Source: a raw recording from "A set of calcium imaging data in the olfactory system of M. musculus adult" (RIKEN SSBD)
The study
The authors use in vivo two-photon GCaMP imaging of sensory neurons, their axon terminals in olfactory bulb glomeruli, and mitral/tufted cells. They compare activity during nasal airflow (natural breathing, artificial sniffing or continuous flow) and during odors at several dilutions.

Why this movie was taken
It is one recording of that collection, with hexylaldehyde at 1:100 (dilution inferred from the file name). The mouse is living and tracheotomized, with artificial sniffing at one cycle per 0.6 s (inferred). GCaMP3, brighter when calcium rises, is in mitral/tufted cells, probably their dendrites in glomeruli (inferred). Both panels show the same 509 x 509 µm field. Left, gray: fluorescence, lightly smoothed. Right: dF/F against the mean of 48-53 s, blurred by 4 µm; black no change, red +30%, yellow +80%, white +150% or more, blue -25%, cyan -50%. The 88 frames are 0.429 s apart (3-frame running mean), covering 39.9 to 77.3 s of an 81 s recording. Odor times were not recorded; onset near 55 s is inferred from signal timing in sampled trials of the series, and the offset is unknown. There is no motion or bleaching correction and the detector offset is not subtracted. Single sniffs are not resolved; fast flicker or banding may be aliasing.

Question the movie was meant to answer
Does mitral/tufted calcium signal change around the odor period, and if so where, when and in which direction?

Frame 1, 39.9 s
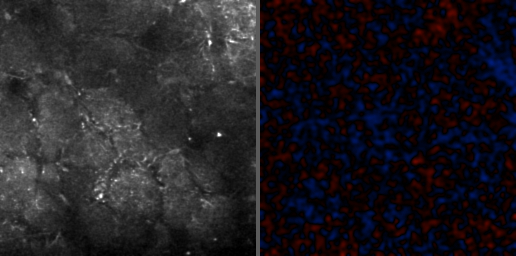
The field is a slice through the olfactory bulb's glomerular layer, where olfactory sensory axons meet the apical dendrites of mitral and tufted cells. From other work, each glomerulus collects axons from neurons sharing one odorant receptor and excites its own set of mitral/tufted cells, while periglomerular and short-axon cells inhibit within and between glomeruli. Here GCaMP3 probably fills the mitral/tufted tufts: several rounded, finely textured domains about 70-100 µm across fit glomerular neuropil, and the bright threads and beads along their borders are probably dendrites or other labelled processes skirting them. Darker gaps may be vessels or unlabelled tissue.

Artificial sniffing keeps drawing air through the nose, and in other work airflow alone activates a substantial share of glomeruli (reviewed in PMC13116878), so this baseline is not necessarily silent. Hexylaldehyde should excite some glomeruli through aldehyde-sensitive receptors, while lateral inhibition could lower calcium in others by reducing their ongoing activity.

At 39.9 s, well before the inferred odor onset, the mitral/tufted cells sit near their reference level. Weak rises and falls are intermixed at a scale finer than a glomerulus, and most of this is probably noise. The broader dip of about 5% beside the brightest processes is more likely fluctuating ongoing activity than movement, because the tissue is displaced by less than about 0.2 µm.

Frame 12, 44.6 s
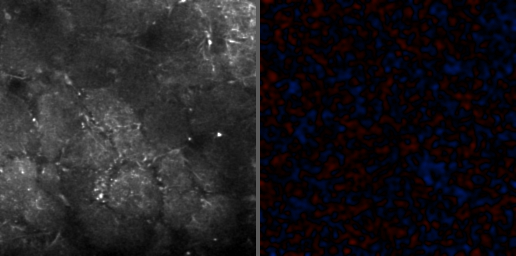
Before the inferred odor onset, the mitral/tufted tufts in a central group of neighbouring glomeruli show a weak, unsteady calcium signal. They go from 2-4% below reference to slightly above by 40.8 s, stay patchily raised by 3-7% with a shifting outline until 43.8 s, and are back near reference at 44.6 s. The rise recurs in the same neighbourhood and is broader than the fine noise. The large glomerulus bordered by beaded processes just below it does not join in.

Airflow-driven input could produce this: in other work sniffing alone excites sensory neurons of many glomeruli (reviewed in PMC13116878), and these would carry that drive to mitral/tufted cells, with no odor needed. The patch crosses glomerular borders, so drive shared between glomeruli is as likely. Tissue movement is not, since displacement stays below about 0.2 µm.

A domain among the bright processes at the upper right behaves differently: its calcium flickers by about 5% with a cycle near 1.5 s. Sniffs every 0.6 s sampled at this frame interval would beat at just that period, so its tufts are probably firing in step with the sniff. These fluctuations set the size an odor response must exceed.

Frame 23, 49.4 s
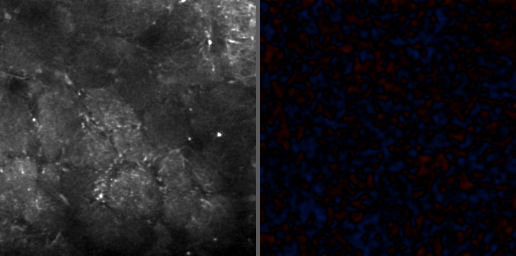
Still before the inferred odor onset, the mitral/tufted tufts in the central glomeruli go through another brief calcium rise. It builds from 45.5 s, peaks at 46.8 s at about 4-8% across several neighbouring glomeruli on the central left, and has largely faded by 47.6 s. It is about as large as the earlier rise but extends into the lower-left glomeruli. The large bead-bordered glomerulus again stays out of it.

Its return in the same neighbourhood favours shared, fluctuating drive, probably airflow-evoked sensory input or spontaneous network activity. The tissue stays in place to within about 0.2 µm, so movement does not explain it. The interval of four to five seconds between these rises is also much longer than the 1.5 s beat expected from under-sampled sniffs.

The upper part of the elongated glomerulus to its right, together with the strip of tissue beside it, follows its own course: about 4% below reference at 44.6 s, about 5% above at 48.5 s, and nearly back by 49.4 s. The calm at the end is partly built in, because these last frames fall within the reference period. No glomerulus holds a lasting change.

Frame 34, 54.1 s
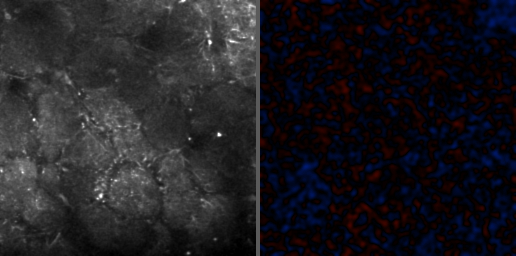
Mitral/tufted cells still show only weak baseline fluctuations, with no sustained odor response up to 54.1 s. Some of these changes now follow single glomeruli. At 50.2 s the upper part of the elongated glomerulus beside the large bead-bordered one dips by about 6% as a compact patch, while the lower-left glomerular group rises by about 4%. The dip is weaker at 51.1 s and gone by 51.9 s. The lower-left group reverses, falling 2-3% below reference at 52.4 s and again, by up to 5%, at 54.1 s.

Opposite changes in separate glomeruli argue against a field-wide brightness shift, and displacement below about 0.2 µm argues against movement. They fit independent fluctuations in airflow-driven input or local inhibition. A broad, faint rise of 1-3% at 51.1 s crosses many borders, so it is more likely shared drive.

The 54.1 s dips, including one of about 5% among the bright processes at the upper right, lie outside the reference period. They are no larger than earlier fluctuations, so they cannot yet be called odor-evoked suppression.

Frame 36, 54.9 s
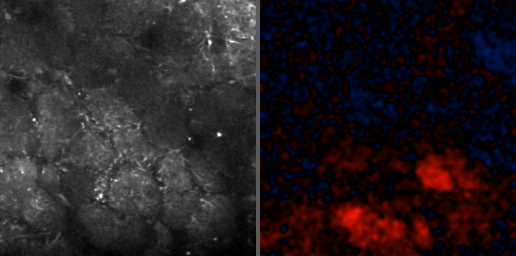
Mitral/tufted cells of selected glomeruli begin a strong calcium rise, probably the start of the odor response. At 54.5 s they are still within baseline flicker. By 54.9 s, tufts in the upper part of the elongated glomerulus, in the dim glomerulus below the bead-bordered one, and in a small neighbour are about 15-25% above reference. Each frame averages in the next one, so the rise may belong to about 55.3 s and be nearly three times as steep.

The compact domains argue against movement or a general brightness change. Receptor-specific sensory input, releasing glutamate onto particular tufts, would explain them; calcium then enters through receptors and voltage-gated channels. However, every rise lies in the lower part of the field, and in repeat trials the boundary between active and silent tissue falls at other heights, as expected if line-by-line scanning catches the onset mid-frame. The silence higher up is therefore not evidence of selectivity. The bead-bordered glomerulus, scanned no earlier than the upper elongated domain yet still near reference, is better evidence.

The upper elongated domain, which also dipped alone at 50.2 s, may be a separate glomerulus rather than part of one. The weak upper-right dip is within baseline size.

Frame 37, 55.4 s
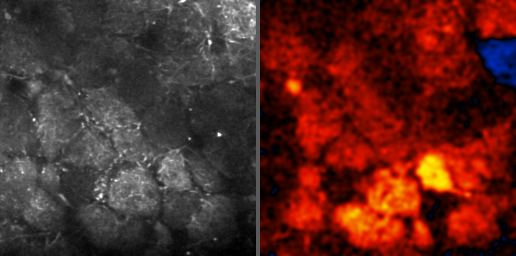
The odor response spreads quickly across the mitral/tufted population. The upper elongated domain climbs from about 20% to 75% above reference. The bead-bordered glomerulus goes from near reference to about 45% within 0.4 s, so its earlier quiet was a delay, not a lack of response. It is scanned no earlier than the upper elongated domain, so this lag of up to a few tenths of a second is probably real and could reflect weaker or slower sensory input, or input recruited by the next sniff. Its patchy interior suggests unequal drive among its dendrites.

Many other glomeruli rise by about 15-30%. The dim glomerulus to the left of the beads and the lower elongated domain stay below 10%, supporting two separate glomeruli in the elongated structure. A round body about 25 µm across, far up on the left, reaches about 50%; it is possibly a tufted cell soma.

At the upper right, calcium falls by about 12% with a sharp edge beside rising tissue. This domain carried sniff-like flicker before odor, so its ongoing firing is probably dropping, through inhibition or lost sensory drive. In other work, falls in mitral/tufted calcium were nearly always matched by reduced glutamate input (PMC8059884).

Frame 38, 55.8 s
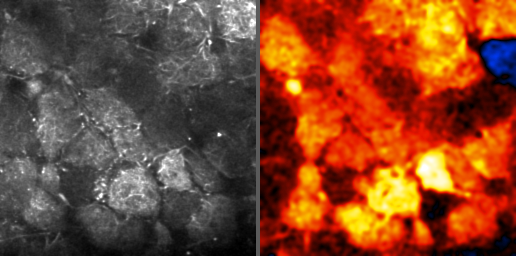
The odor response becomes widespread strong excitation, as mitral/tufted tufts in a second, distant group of glomeruli rise steeply. The upper-right group climbs from about 15-25% to 55-80% above reference within about 0.4 s, and a glomerulus at the upper left rises from about 15% to 50-60%. Their textured tufts now stand out in raw fluorescence, so these are local responses rather than spillover from the early group. Their apparent delay is probably mostly line-by-line scanning: in repeat trials the edge of the first response moves to other heights in the field. No slower or weaker sensory input is needed to explain it.

The early domains are still higher: the upper elongated one is near 125% and the bead-bordered glomerulus near 90%. The stepwise climb over several frames partly comes from three-frame averaging, so the underlying rise is steeper than it looks.

The dim glomerulus left of the beads and the lower elongated domain remain near reference or only slightly raised, so the drive is still selective. The upper-right suppressed domain holds about 12-15% below reference beside strongly excited neighbours, consistent with lateral inhibition but equally with reduced sensory input.

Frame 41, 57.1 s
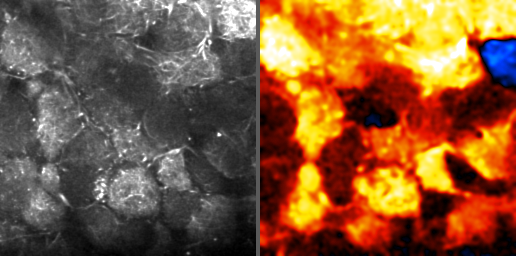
The mitral/tufted response now splits, as some glomeruli keep gaining calcium while others shut off. Tufts of the upper-left and upper-right groups pass 100%, though the round upper-right glomerulus already turns down after 56.7 s; the central-left column reaches about 70%. The first responders peak near 56.2 s and then decline: the upper elongated and bead-bordered domains are still near 90%, but the dim glomerulus below the beads loses about half its rise. The compact body at the left, possibly a soma, peaks near 140% and is already falling.

Weakly excited central glomeruli, and a wedge beside the upper elongated domain, fall to or near reference by 57.1 s. One central patch dips slightly below it in places, and its raw tuft texture fades. Their loss while neighbours brighten argues against out-of-focus light as the main source of their earlier rise.

Brief input followed by GCaMP3 decay could explain the falls. The sharp borders could mean added inhibition, from periglomerular, short-axon or granule cells, which would sharpen contrast between glomeruli. Weakening glutamate input is at least as likely, since in other work it accompanied nearly all mitral/tufted calcium suppression (PMC8059884). The upper-right suppressed domain deepens from about -13% to -20%.

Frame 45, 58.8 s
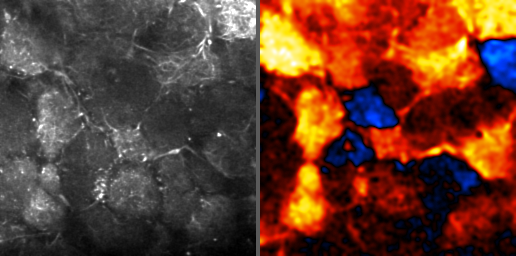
The mitral/tufted response narrows further: several strong responders lose their calcium signal, while suppression spreads through the centre. Tufts in the upper elongated domain drop from about 90% above reference to just below it in 1.7 s, and the bead-bordered glomerulus fades almost as fast. The round upper-right glomerulus falls from about 105% to 40%, its neighbour crossed by fine dendrites from about 130% to 75%, and the possible soma at the left returns nearly to reference. The upper elongated signal roughly halves every frame, which would fit indicator decay after firing largely stops. The upper-left group stays above 100% and the central-left column loses only about a fifth, so a general odor offset is unlikely; sensory adaptation or delayed inhibition probably ends these responses.

The central patch deepens to about -13%, reaching -25% at its darkest, and the wedge beside the elongated domain and a domain left of centre fall 5-8% below reference. Their sharp borders point to loss of ongoing, probably airflow-driven, firing, through local inhibition or reduced sensory input.

A process along the elongated domain's upper edge stays bright as those tufts go dark. It probably belongs to another cell, perhaps one serving the still-active glomerulus it meets on the right.

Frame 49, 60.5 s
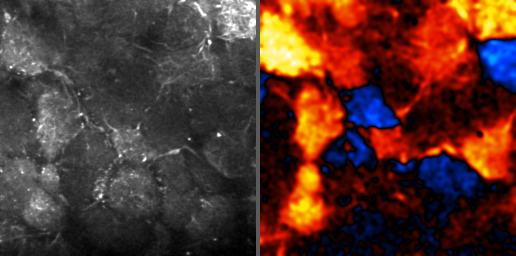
The mitral/tufted response settles into a contrast between a few persistently active glomeruli and several suppressed ones, while another strong responder fades. In the upper-right group, the glomerulus crossed by fine dendrites falls smoothly from about 75% to 35% above reference, but the one at the far corner stays strong, as do the upper-left glomerulus and, with a slight decline, the central-left column. This uneven loss again argues against a general odor offset; adaptation differing between receptor types, or local inhibition, would explain it.

The upper elongated domain, among the first excited, now sits about 10% below reference, at the same level as the wedge beside it. The two still look like separate units, because the wedge's rise was a third as large and ended a second earlier. GCaMP3 decay alone would stop at baseline; this undershoot suggests firing below its pre-odor rate, through delayed inhibition or weakened airflow-driven input. The bead-bordered glomerulus merely returns near reference, so strong excitation need not end in suppression. The upper-right suppressed domain levels off near -24%, while the central one is still deepening, from about -13% to -16%, indicating a lasting state rather than a brief dip.

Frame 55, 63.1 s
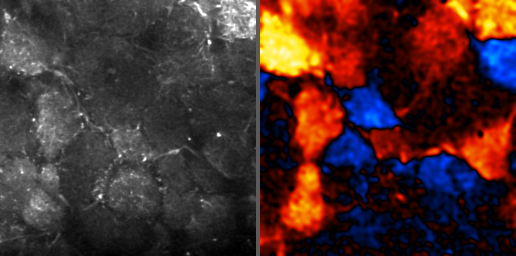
The mitral/tufted response slowly runs down without switching off, while suppression becomes more uniform. Tufts in the glomerulus crossed by fine dendrites fall from about 35% to 15% above reference, those of the round domain above it only from 30% to 23%, and the central-left column and the active glomerulus on the right lose about a quarter of their signal, but the upper-left glomerulus stays near 100%. Over 2.6 s this is slower than the earlier collapse of the first responders, so it probably reflects gradually weakening drive rather than a sudden odor offset. In other work, glomerular habituation to prolonged odor was traced mainly to the sensory neurons (PMC4585128).

A thin process reaching from the fine-dendrite glomerulus toward the central suppressed patch dims in step with it along its shaft, so both probably belong to the same cell or cells.

Suppression fills in the domain left of centre, which deepens from about -8% to -14% as a small residual rise in its middle disappears, and the central patch deepens slightly to about -20%. This suggests continuing inhibition or lost airflow-driven input. The fall across the lower field is only a few percent, patchy, and crosses glomerular borders, so bleaching or slight movement could contribute.

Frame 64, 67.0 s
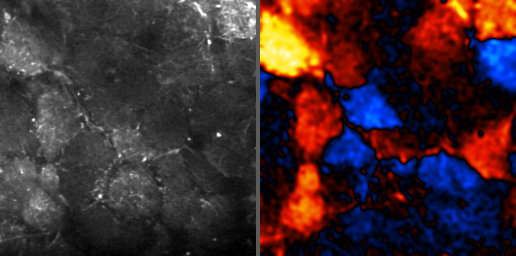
The mitral/tufted response keeps running down slowly and unevenly, while suppression holds. Tufts in the central-left column and the domain beside the upper-left glomerulus lose roughly a third of their rise over 3.9 s, and the strong far-corner glomerulus also weakens, yet the upper-left glomerulus stays near 100%. GCaMP3 would probably clear faster than this if firing stopped, so odor drive probably continues but adapts at different rates. The lower part of the fine-dendrite glomerulus and its process toward the central patch fade to near reference, while its upper part stays raised, so two glomeruli may overlap here.

The central and upper-right suppressed domains hold near -20% and -25% even as several excited neighbours weaken. Their 1.5 s flicker from before odor, probably the beat of under-sampled sniffs, has vanished, while the far-corner, central-left and right-hand glomeruli now carry it. Suppression therefore seems to remove ongoing sniff-driven activity, through lasting inhibition or through sensory input that no longer follows the airflow.

The faint fall across central and lower tissue may include bleaching, though the bead-bordered glomerulus stays near reference, which limits a uniform loss.

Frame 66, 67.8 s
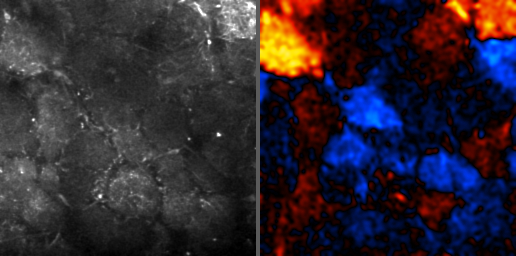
Mitral/tufted excitation now collapses in several glomeruli at once, the first sign that the odor may have ended or that drive has dropped broadly. The lower-left tufts fall from about 50% to below 10% above reference in 0.8 s, the central-left column and active right-hand glomerulus fall in step from 20-25% to about 6%, and the small domain above the beads goes slightly below reference. Unlike the earlier staggered run-down, this shared, rapid fall probably reflects GCaMP3 decay after firing drops. In two repeat trials the same glomeruli fall at the same time, so a scheduled odor offset is the likely cause.

The upper-left glomerulus loses about a quarter of its rise and the far-corner one hardly changes, perhaps because their receptors keep responding to residual odor.

The lower elongated domain does the opposite, moving from about 5% below reference to about 10% above while its raw tufts brighten. This could be rebound after inhibition lifts, or a sensory off-response, and confirms that it acts separately from the upper domain. The established suppressed domains hold near -25%, so their inhibition or loss of input has not yet reversed.

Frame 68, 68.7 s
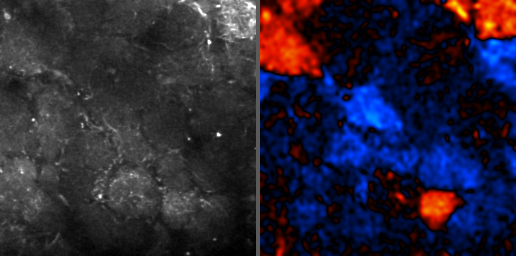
Excitation from the odor period keeps shutting down, while mitral/tufted tufts in the lower elongated domain switch on strongly, a delayed response resembling an off-response. They climb from about 10% to 40-45% above reference in 0.9 s, across the whole domain and up to a sharp border with the still-suppressed upper domain, and they brighten in raw fluorescence. The same domain rises at the same moment in two repeat trials. It was only slightly suppressed earlier, while the deeply suppressed central and upper-right domains stay between -20% and -25%, so rebound from inhibition alone explains it poorly. Sensory neurons firing as odor clears, or selective loss of local inhibition, are probably better candidates.

The upper-left glomerulus now falls from about 75% to 35%. The central-left column reaches reference, the right-hand glomerulus goes slightly below it, and the lower-left tufts overshoot to about 10% below, strengthening the case for odor offset; the far-corner glomerulus still holds above 30%. The overshoot suggests firing in the lower-left tufts briefly under its pre-odor rate. Suppression in the upper elongated and left-of-centre domains is unchanged, so only the upper-right domain shows a slight lessening.

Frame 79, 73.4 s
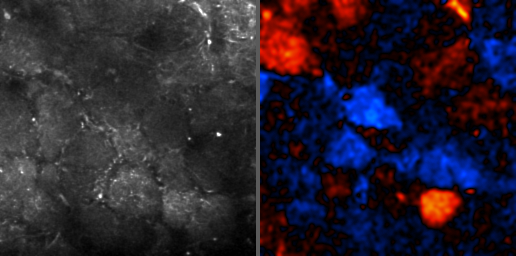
The odor response gives way to a slower after-phase, in which different mitral/tufted populations recover, persist or become active again. Far-corner tufts fall steadily from about 35% above reference to slightly below it, and the suppressed domain beside them recovers from about -22% to roughly half that. This paired decline fits lateral inhibition driven by that glomerulus, though shared odor clearance could also explain it. The central suppressed patch barely changes, so it probably has another source of inhibition or has lost airflow-driven input.

The lower elongated domain holds its rise near 45-50% for over 4 s, too long for a brief rebound spike followed by GCaMP3 decay. The upper-left glomerulus levels off near 25-30%; residual odor or continuing network drive probably sustains it.

Three weaker rises emerge. A small glomerulus between the upper-left and upper-right groups, which had reached about 70% during the odor and returned to reference by 68.7 s, climbs again to about 15-20%. The fine-dendrite glomerulus gains nearly 10%. A domain bordering the formerly active right-hand glomerulus, which scarcely responded to the odor, rises by 5-8% from 70.4 s, while the right-hand glomerulus itself stays just below reference. These keep their shape, suggesting late reactivation or release from inhibition.

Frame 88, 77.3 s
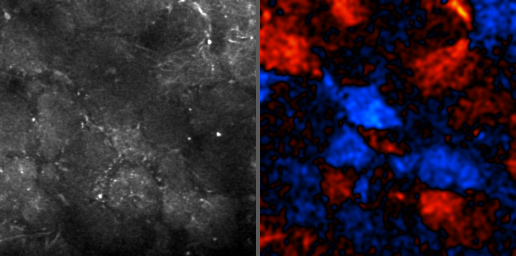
The mitral/tufted network has not returned to its pre-odor state when the movie ends, about 10 s after the inferred odor offset. Tufts in the fine-dendrite glomerulus gain calcium, unevenly, from about 10% to 20% above reference, and the small glomerulus between the two upper groups reaches 20-30%. The domain bordering the right-hand glomerulus stays 5-10% up. Late reactivation is therefore glomerulus-specific, probably reflecting renewed airflow-driven input or release from inhibition.

The lower elongated domain's off-like response fades from about 45% to 25-35%, and a neighbour on its right reaches 5-10% from about 75.2 s. During this after-phase the lower elongated domain has carried the 1.5 s beat expected of under-sampled sniffs, which it lacked before, so it is probably being driven sniff by sniff rather than by one rebound. The upper-left glomerulus declines only slightly.

Far-corner tufts go to about 14% below reference, with dimmer raw fluorescence, as the suppressed domain beside them approaches reference and regains its sniff-like flicker. This still fits lateral inhibition lifting there, while the far-corner undershoot suggests delayed inhibition or reduced input. The central patch stays near -24% and the upper elongated domain near -14%, so these do not follow the odor's end. Across the whole field the typical change is only about -1%, so bleaching contributes little.

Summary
Each glomerulus relays input from one receptor type to its own mitral/tufted cells, while local interneurons can inhibit them. GCaMP3 reports calcium in what are probably these cells' dendritic tufts. Before odor (39.9-54.5 s), tufts fluctuated by only a few percent, and some, most clearly at the upper right, flickered at the 1.5 s beat expected of under-sampled 0.6 s sniffs, probably ongoing airflow-driven activity. From 54.9 s glomeruli were excited, some beyond 100% above reference. Their apparent spread across the field is mostly line-by-line scanning, though the bead-bordered glomerulus probably did lag. From 56-59 s, the first responders collapsed while sharply bordered domains fell below reference, eventually to about -25%, and lost their flicker, through inhibition or loss of input. In other work such suppression usually accompanied reduced glutamate input (PMC8059884). The remaining excitation ran down unevenly until 67.0 s, consistent with adaptation. At 67.4-68.7 s several glomeruli dropped together, probably after odor offset, as the lower elongated domain switched on. By 77.3 s the far-corner glomerulus had crossed below reference and its suppressed neighbour had nearly recovered, but central suppression and a few raised glomeruli remained.

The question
Yes: mitral/tufted calcium changes strongly, in both directions, by glomerulus. Excitation appears at 54.9 s below and beside the bead-bordered glomerulus and is strong in the upper-left and upper-right groups by 55.8 s; differences of one frame cannot order distant glomeruli. Suppression is visible at the upper right from 55.4 s (about -12%, deepening to -25%) and in the centre by 57.9 s and left of centre by 58.8 s, and persists at 67.0 s. The lower elongated domain rises late, from 67.4-67.8 s. Two repeat trials show the same main pattern, with onset near 55 s and a shared fall near 67.5 s, so the link to a timed stimulus is good. The link to odor itself remains inferred: odor times were not recorded, there is no blank-air trial, and 77.3 s shows no full return. Drift stays near 1 µm and the field ends about 1% from reference, so movement or bleaching is an unlikely main cause.

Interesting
1. The upper elongated domain went from over 100% above reference to below it within about 3 s and stayed 10-15% down, in all three trials. The bead-bordered glomerulus returned near reference here but kept 10-35% at 67 s in the repeats, so its decline varies between trials. Delayed inhibition or adaptation may differ between glomeruli. The sequence is clear, the cause uncertain. Imaging sensory terminals alongside tufts, with and without GABA receptor blockade, would separate inhibition from lost input.

2. The lower elongated domain rose to 45-50% from 67.4-67.8 s, in all three trials at the same time, was still 25-35% up at 77.3 s, and carried sniff-like flicker. This could be a sensory off-response or disinhibition; off-responses that track odor duration are known in cells around glomeruli (PMC3578271). Varying odor duration should shift it if offset is the cause.

3. The upper-right suppressed domain lost its sniff-like flicker during the odor and regained it as its far-corner neighbour's excitation faded, while the central patch stayed near -25%; the repeats agree. Suppression may have separate sources. Elsewhere, strong lateral inhibition was sparse and unrelated to distance (PMC6367436), so neighbourhood alone proves little. Silencing the far-corner glomerulus optogenetically would test the link.

